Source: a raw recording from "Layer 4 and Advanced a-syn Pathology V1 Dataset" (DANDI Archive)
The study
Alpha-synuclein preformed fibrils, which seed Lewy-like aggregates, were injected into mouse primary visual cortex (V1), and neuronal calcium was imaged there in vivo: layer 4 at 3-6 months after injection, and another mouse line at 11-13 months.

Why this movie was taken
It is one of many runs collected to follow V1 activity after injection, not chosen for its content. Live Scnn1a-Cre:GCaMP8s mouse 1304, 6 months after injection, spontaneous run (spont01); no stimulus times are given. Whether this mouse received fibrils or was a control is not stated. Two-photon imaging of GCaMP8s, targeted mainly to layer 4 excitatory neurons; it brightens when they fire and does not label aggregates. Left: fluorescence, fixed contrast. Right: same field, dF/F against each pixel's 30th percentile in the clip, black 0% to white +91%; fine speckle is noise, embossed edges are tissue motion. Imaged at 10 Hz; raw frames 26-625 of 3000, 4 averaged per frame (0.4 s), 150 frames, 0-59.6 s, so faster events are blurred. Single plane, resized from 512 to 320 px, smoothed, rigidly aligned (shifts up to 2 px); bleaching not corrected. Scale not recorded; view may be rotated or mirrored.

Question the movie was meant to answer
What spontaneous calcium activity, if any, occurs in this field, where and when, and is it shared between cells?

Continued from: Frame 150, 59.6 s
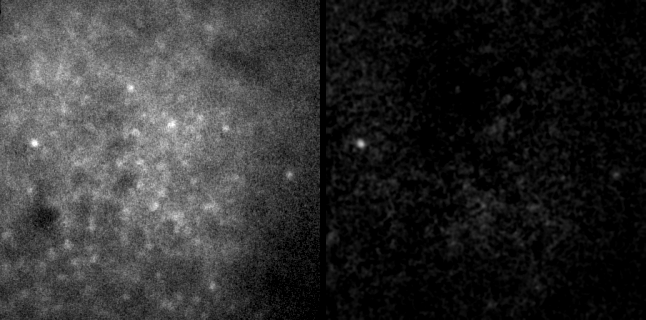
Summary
In other work, layer 4 neurons of V1 receive thalamic input that cortical excitation amplifies (PMC5199194), restrained by local inhibition. Spiking admits calcium, which brightens GCaMP8s until it is cleared. Here, activity was sparse and passed from cell to cell. Two separated neurons reached the display ceiling by 2.4 s and stayed high until about 8-9 s, while a confined patch was active at about 4.8-6.4 s. Other cells then took over, including one low in the field that became strong at 16.4 s. At 20.4-20.8 s at least four separated neurons became active almost together, then diverged; one stayed raised for some fifteen seconds. Activity narrowed sharply from about 36 s, with a lull near 40 s broken by one burst at 38.8 s. It returned in a few cells, including an upper-field neuron active for most of 42-59 s, two neighbours that switched on together at 49.6 s, and one abrupt burst at 59.2 s. Repeated field-wide dips, as at 13.2 s, took similar fractions from most regions and kept the resting pattern of somata, so they probably reflect changes in light rather than silencing or marked axial movement.

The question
The movie answers this partly. Spontaneous activity clearly occurs: compact, soma-sized signals rise and fall individually across the expressing tissue throughout the minute. Activity on the poorly expressing flank is undersampled. Most firing is cell-specific, with neighbours changing in opposite directions. Sharing also occurs in small groups: several cells start together at 4.0-4.8, 12.8 and 20.4 s. Some partnerships recur. The low cell and the neuron above it brightened together at 20.4 and again at 49.6 s, and three cells active together around 10-13 s returned together at 20.4 s. Confined patches of tissue were active below centre, in one lower corner and in the upper field, the last two more than once. The number of coincident onsets is within what chance could produce, and out-of-focus light and 0.4 s averaging prevent a firm conclusion. Nothing here reveals any effect of fibrils.

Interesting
1. Some neurons stay bright for seconds, one for about fifteen. This could mean sustained spiking through recurrent excitation, or slow calcium clearance. I am fairly confident of the plateaus, less so of their cause. Unsaturated 10 Hz traces with spike inference, then cell-attached recording, would separate these; comparing fibril-injected and control mice would test any link to pathology.

2. Small groups switch on together, diverge, and in part reappear, at 20.4 and 49.6 s. They could be recurring assemblies or chance overlaps; my confidence is moderate for the repeated pair and low for the rest, since they were picked out after the fact. Neuropil-corrected traces from all 3000 frames could be tested for repeated membership against time-shifted data.

3. Field brightness falls by nearly 30% over the minute, and strongly active cells become fewer from about 36 s. The overall fading could be early-run bleaching, focal drift or settling, and makes later firing look weaker than it is; the drop at 36 s remains when cells are judged against their surroundings. Lower arousal or thalamic drive could cause it; I am unsure. Pupil and running records, plus a calcium-independent reference label, would help distinguish these and show what makes the whole field flicker.

